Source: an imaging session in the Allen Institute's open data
# A hundred micrometres apart: running and stillness favour different depths of mouse visual cortex

Running is usually said to turn visual cortex up. In this mouse the effect depended on how deep a cell lay. Excitatory neurons 275 µm below the surface behaved as expected: they answered pictures more strongly during running, and most strongly when the picture had just changed. Neurons only 100 µm above them often lost activity during running. Many kept up a background activity while the mouse stood still in front of a blank screen. Running halved that activity, and in the still mouse a stream of familiar pictures also held it down. When one picture failed to appear, the upper cells surged, but only if the mouse was standing still.

That surge looks like a signal of surprise. Much of it is probably simpler: cells returning to what they do when nothing suppresses them. Everything measured here comes from one session in one animal.

## The circuit and the experiment

Primary visual cortex (V1) passes signals to a ring of higher areas. These include the lateromedial (LM) and anterolateral (AL) areas, and the anteromedial area (AM), which borders parietal cortex. Pyramidal cells in layer 2/3 carry much of this traffic, and the layer is not uniform. In V1 its lower cells receive more ascending input from layer 4 and respond more strongly to visual stimuli, while its upper cells draw more input from within the layer (Weiler and colleagues, 2022, Cerebral Cortex).

A five-month-old male mouse carried the calcium indicator GCaMP6f in its excitatory neurons. A two-photon microscope followed 405 of them, about 11 times a second. Of these, 242 "upper" cells lay at 175 µm in all four areas, and 163 "lower" cells lay at 275 µm in LM, AL and AM. The lower V1 field failed quality control.

The mouse had been trained to lick when a repeating picture changed, and had seen these eight photographs in 16 earlier sessions. This was its first passive session, with no reward to earn, and only its second with omissions. For an hour a picture appeared for 0.25 s in every 0.75 s. The picture changed 353 times and was omitted 178 times. Five minutes of grey screen came before and after, and a repeated film clip ended the session.

The mouse ran for 30% of the picture hour, in bouts of about six seconds. It also took a nearly unbroken 20-minute rest. During long rests, meaning more than 30 s without running, its pupil was 24% narrower than during runs. It still noticed changes: when running, it briefly slowed by 3.9 cm/s after a change, against 1.1 cm/s after a repeat.

"Activity" below means the summed size of calcium events, with each cell scaled to its own session average. Ranges in brackets are 95% intervals.

## Running quiets upper cells and strengthens lower ones

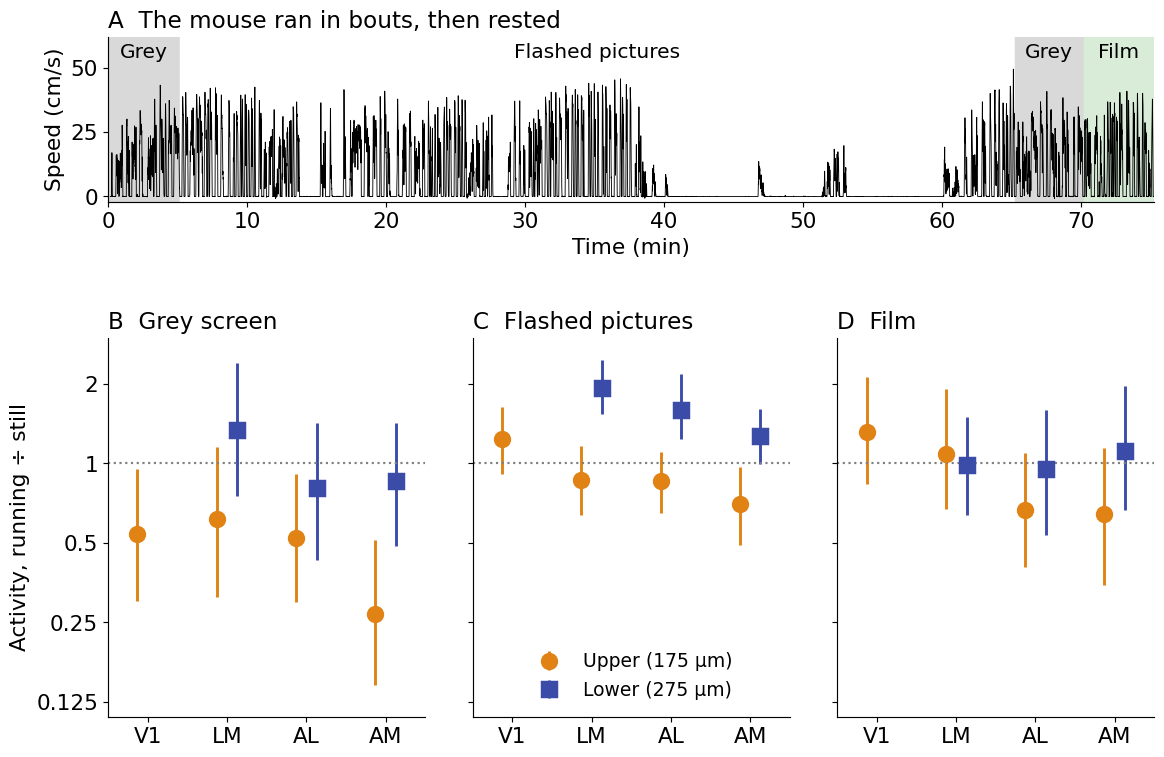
On the grey screen, running cut the activity of upper cells to 0.49 of its stationary level (0.35–0.69). The fall appeared in all four areas and was deepest in AM, at 0.27. It was the same size in the two grey periods, an hour apart. Lower cells were unaffected on average, at 0.99.

With pictures on the screen, running raised the activity of lower cells 1.56-fold (1.35–1.83). The gain was 1.9 in LM, 1.6 in AL and 1.3 in AM. The upper cells directly above them gained nothing, with ratios of 0.86, 0.86 and 0.70. Among lower cells, running reliably excited 53 and suppressed 9. Among the 175 upper cells of the same areas, it excited 19 and suppressed 34. Upper V1 fell in between, with a ratio of 1.2.

Arousal, as far as the pupil shows it, does not explain the split. At matched pupil size the ratios in the higher areas were 1.58 below and 0.88 above. The split also held for events that clearly belonged to the cell body and not to the neuropil, the surrounding mesh of axons and dendrites. A simple loss of focus is unlikely, because silent cells stood out from their surroundings about as clearly during running as in stillness.

The rule has limits. Depending on the area, only 52–77% of upper cells declined on grey, so a strongly affected subset carries the halving. In lower AM the gain vanished when running was compared with brief pauses alone. During the film, the depth difference disappeared in LM and was uncertain elsewhere.

Other work shows that running recruits all three major classes of inhibitory interneuron in V1, in a way that depends on what the animal sees (Pakan and colleagues, 2016, eLife). A plausible mechanism is that running adds both inhibition and visual gain. Cells with strong ascending input would come out ahead, and cells living on local background activity would lose. No interneurons were recorded here, so this is a guess.

## Familiar pictures rearrange activity more than they add to it

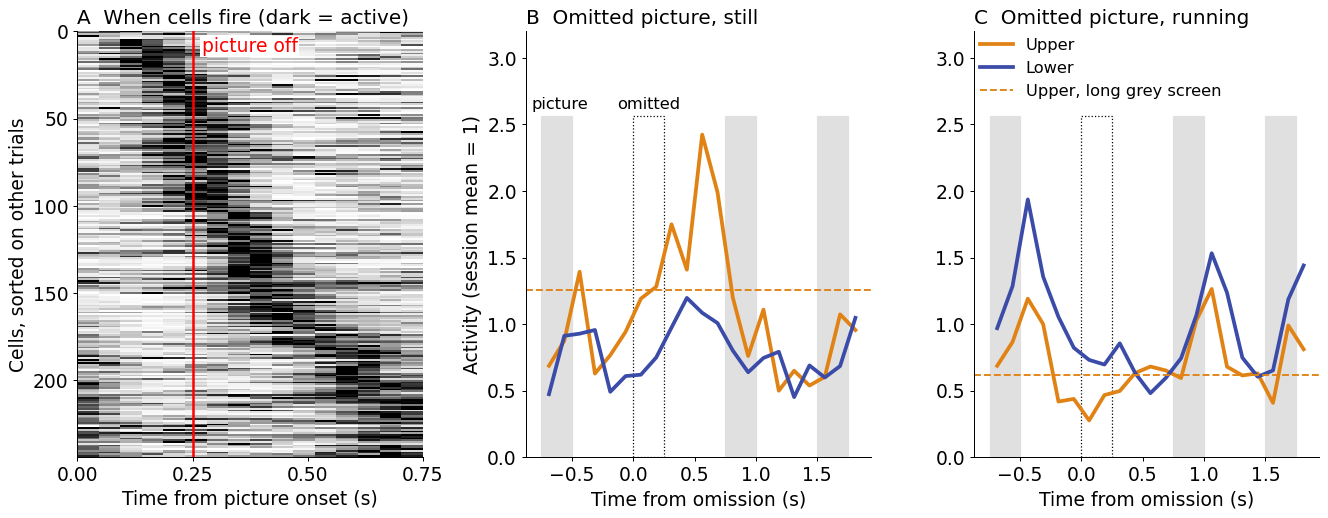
The average cell produced 1.6 detectable events per minute on the grey screen and 1.7 during the pictures. The film drove 3.6. The same cells were therefore capable of much more than the well-learned pictures drew from them. The near tie between grey and pictures hides two opposite effects. During running, pictures raised activity to 1.4 times the grey-screen level (1.1–1.7), while in stillness they lowered it by a quarter.

The pictures also controlled when cells fired. Of the 405 cells, 244 followed the rhythm of the flashes. Only 82 were most active during the picture or just as it ended. Another 97 preferred the following quarter second, and 65 preferred the last part of the grey gap. For 84% of these cells, the preference was the same in two separate halves of the trials.

The late cells made up 19% of upper cells and 11% of lower cells, and as a group they were suppressed. In the stationary mouse, each picture pushed them down to about a third of their grey-screen activity. They were still at 47% in the quarter second after it, and recovered fully only just before the next picture. Recovery was not all they did. Just over half were selective among the pictures, and late in the gap after their favourite these reached about twice their grey-screen level.

Suppression was visible in the upper population as a whole. During brief pauses between runs, the picture stream held upper cells at 0.65 of their grey-screen level (0.52–0.84), while lower cells stayed at 1.05. A plausible cause is that each picture excites a few well-matched cells and recruits broad inhibition that lasts about half a second.

## A missing picture releases upper cells, if the mouse is still

On 109 omissions the mouse was stationary, and upper cells were 2.1 times as active as in an ordinary picture cycle (1.5–2.8). On 55 omissions it was running, and the ratio was 0.71 (0.45–1.07). Thirty-four cells, 8% of the total, were individually more active during omissions. Thirteen were in V1, a fifth of the cells recorded there. Lower cells showed a weaker rise in stillness, 1.4-fold, although the difference between depths was not itself reliable.

Several observations point to release from suppression. The rise began in the ordinary gap, before the picture was due. It continued through the omission, peaked about 0.6 s after the missed onset, and collapsed when the next picture arrived. About half of the 34 cells belonged to the late, suppressed group. The typical omission cell was also twice as active on the long grey screen as during the picture hour, whereas the typical other cell was a third less active.

Release would also account for the dependence on behaviour. In a running mouse the upper cells have little background activity to return to, and during an omission they settled at about that low level.

Whether the surge goes beyond simple release is unsettled. In stillness, upper activity briefly approached twice the grey-screen level, but over the whole omission it averaged 1.3 times that level (0.9–1.8), which is not a reliable excess. The figure shrank to 1.1 when cells were not scaled to their own averages. Any true overshoot could be a rebound from inhibition or an expectation signal. This session cannot separate the two.

Electrical recordings in the same task likewise found that visual cortical neurons ramp through an omission, with no distinct response at the expected time (Nitzan and Buzsáki, 2025, Science Advances). VIP interneurons, which can free pyramidal cells from inhibition, also ramp when familiar pictures are omitted (Garrett and colleagues, 2020, eLife). They might contribute here. However, running generally excites VIP cells, and running abolished this response.

## Lower cells mark a change, for exactly one showing

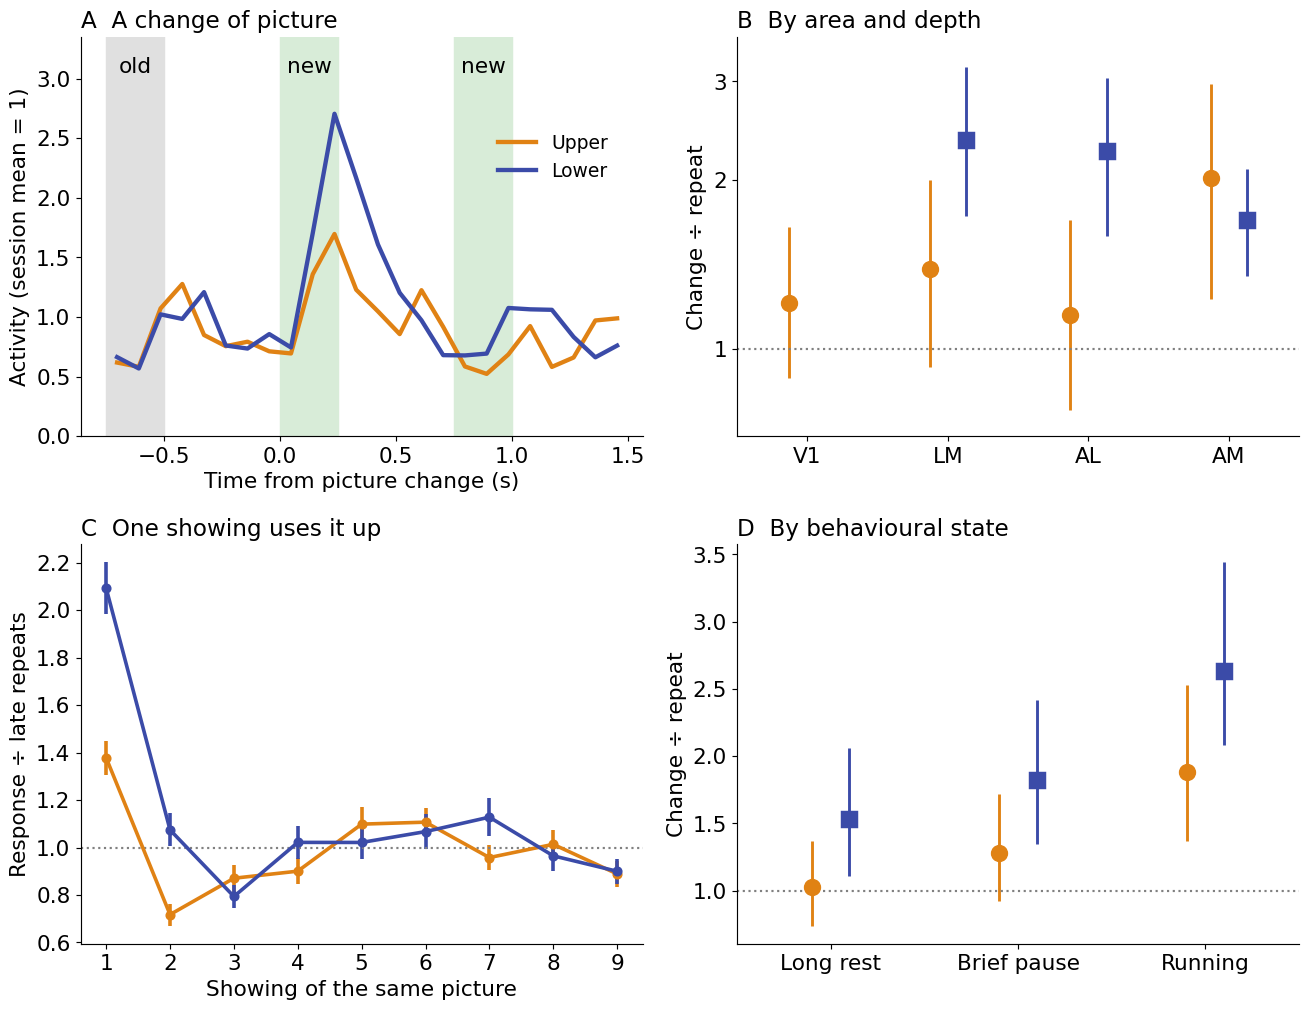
In the first half second after a change, lower cells were 2.1 times as active as after the fifth or later showing of a picture (1.7–2.5). Upper cells reached 1.4 times (1.1–1.7). The contrast was clear in LM, 2.4 against 1.4, and in AL, 2.2 against about 1.15. Upper V1 barely distinguished a change, at 1.2. Moments when a change could have occurred but did not produced no increase.

AM broke the pattern, with 1.7 below and 2.0 above. Its upper field held the most striking cell of the session. This cell fired on 46% of changes and 7% of late repeats, and supplied about two thirds of its field's extra calcium signal. Even so, it was no general change detector: it answered five of the pictures and ignored the other three. Of the 55 cells with a reliable change response, 46 were selective among the pictures.

One showing used up the extra response. By the second, lower cells were already at 1.07 of their settled level, and on the third they dipped to 0.8. Upper cells undershot sooner, to 0.72 on the second showing, and recovered over the next two or three. An omission lengthened the gap from 0.5 to 1.25 s, yet the lower population showed no recovery on the next picture, at 0.98. The exceptional AM cell did partly recover, firing on 22% of those showings.

The size of the signal followed behavioural state. In lower cells, the change response was 2.6 times the repeat response during running, 1.8 times during brief pauses and 1.5 times during long rests. In upper cells it went from 1.9 to 1.3 to 1.0. Long rests fell mostly late in the hour, but the step between running and pausing was present in the first half hour too. A resting mouse thus kept a change signal at the lower depth and had none detectable in the upper average. Its survival at rest also shows that slowing down did not cause it.

The probable mechanism is adaptation specific to each picture's inputs. Networks with depressing synapses can solve this task and resemble the recorded cortex (Hu and colleagues, 2021, PLoS Computational Biology). If that is the mechanism here, depression must be nearly complete after one flash and must largely outlast 1.25 s. The undershoots hint at additional, lingering inhibition.

## Over the hour, state mattered more than fatigue

More than 4,600 flashes did not wear the circuit down. Activity during repeats in the last quarter hour was 1.08 times that in the first (0.96–1.21). During running it actually grew 1.4-fold, for reasons this session does not reveal.

The response to changes fell by 40% from the first quarter hour to the third, which could pass for habituation to unrewarded events. But the third quarter was mostly rest. When the mouse ran again in the last quarter, its change response was 0.98 of the early running value, though only 16 changes fell in those runs and the range is wide (0.5–1.6). Because repeat responses had grown, a change now stood out only 1.7-fold, against 2.8-fold at first. That fall was not reliable either, so some habituation remains possible.

The pattern for each picture was stable. A readout built on the first quarter hour identified 84% of pictures during running in the second quarter and 86% in the last. After so many sessions with these pictures, most slow habituation may already have run its course.

## The start of a run brings a burst that begins before the wheel turns

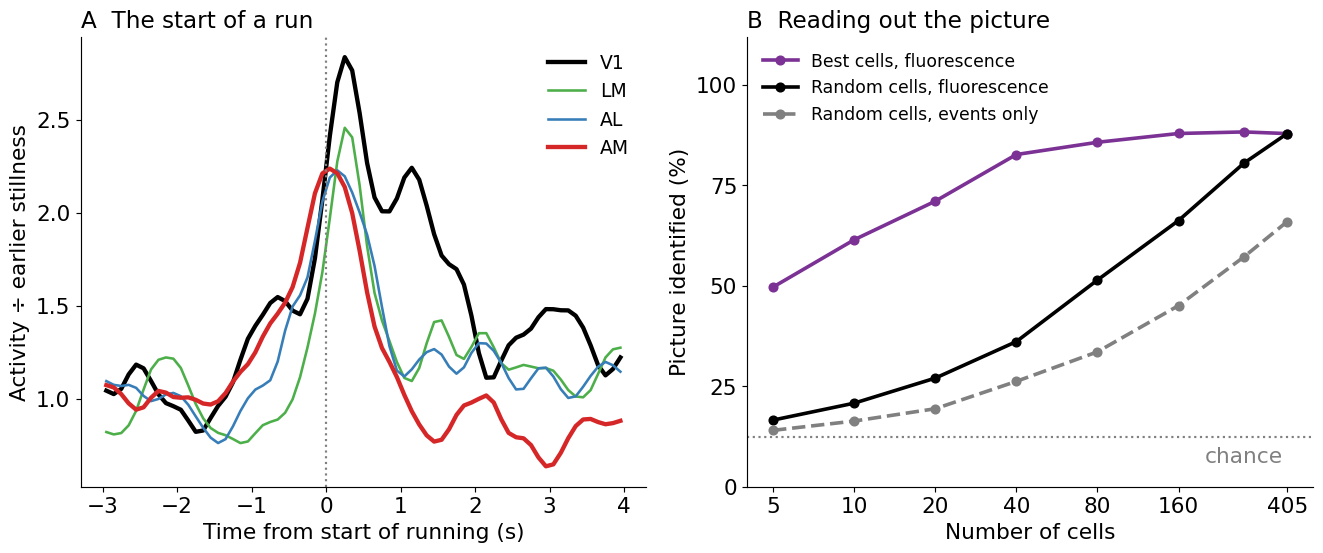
Whatever running did later, it opened with a burst at both depths. Across 126 starts, cells in every area reached 1.9 to 2.5 times their earlier activity in the first 0.75 s. AM cells had already doubled their activity in the half second before the wheel moved (1.4–2.9), and AL cells had reached 1.8 times. V1 rose nearly as much, though less reliably, and LM rose little.

AM's neuropil rose 0.11 s ahead of V1's (0.07–0.16). The cell bodies suggested the same order but were too noisy to establish it. AM was also first to finish. Between 1.5 and 4 s into the run it was at 0.85 of its earlier level, while V1 remained at 1.4.

AM may therefore mark the transition into movement. Input from frontal or parietal circuits preparing the run is a reasonable guess. But the wheel is a late sign of movement: the eyes, and the brain itself, began to shift 0.1–0.2 s before it turned. In the few starts on a grey screen, the burst was weaker and the early rise undetectable, so shifts of the retinal image probably contribute.

## A few dozen cells carry most of the picture's identity

In all, 226 cells (56%) distinguished among the pictures, but their large events were rare. The median selective cell produced one on only 4–5% of showings of its favourite picture. About 2% of all cells did so on a typical repeat.

Together the cells were nonetheless informative. Their fluorescence just after a flash identified the picture on 88% of held-out trials, where chance is 12.5%. Accuracy was about 95% during running and 81% during long rests. Discrete events alone gave 66%. Much of the difference arises because fluorescence lingers from earlier showings: just before a repeat, it already identified the picture 70% of the time. On the first showing of a new picture, fluorescence and events both gave about 80%. Some of the information may belong to nearby processes, since the neuropil alone gave 74%.

The information was very unevenly shared. Eighty random cells reached 51%. The five best cells, chosen on separate trials, reached 50%, and the best 40 reached 83%. With 45 cells per field, lower cells beat upper cells in AL (48% against 25%) and AM (45% against 34%), but not in LM (31% against 32%).

Such concentration is expected when narrowly tuned cells meet only eight pictures, because few cells find their match. Indeed, 48 of the 108 cells that followed neither the rhythm nor the identity of the pictures responded reliably to the film.

Behaviour could be read from the same population. On a scale where 0.5 is chance and 1 is perfect, events separated running from stillness at 0.73 with 80 random cells and 0.91 with all of them. They separated changes from repeats at 0.86 with all cells.

## How far this goes

Each area and depth is represented by one field, and the two depths were imaged with separate beams. The lower fields were hazier and may approach layer 4. No cell appeared to be counted at both depths. A little screen light leaked into the microscope. It confirmed the timing to about 25 ms and had little effect on the measures used here. Calcium events miss many spikes, so the rates given are not firing rates.

Within those limits, the session suggests a difference of emphasis between the depths. Both report what has just appeared, but lower cells mostly do so more strongly, especially when the animal is moving. Many upper cells also carry a background activity that both running and pictures suppress, and that returns when both stop.

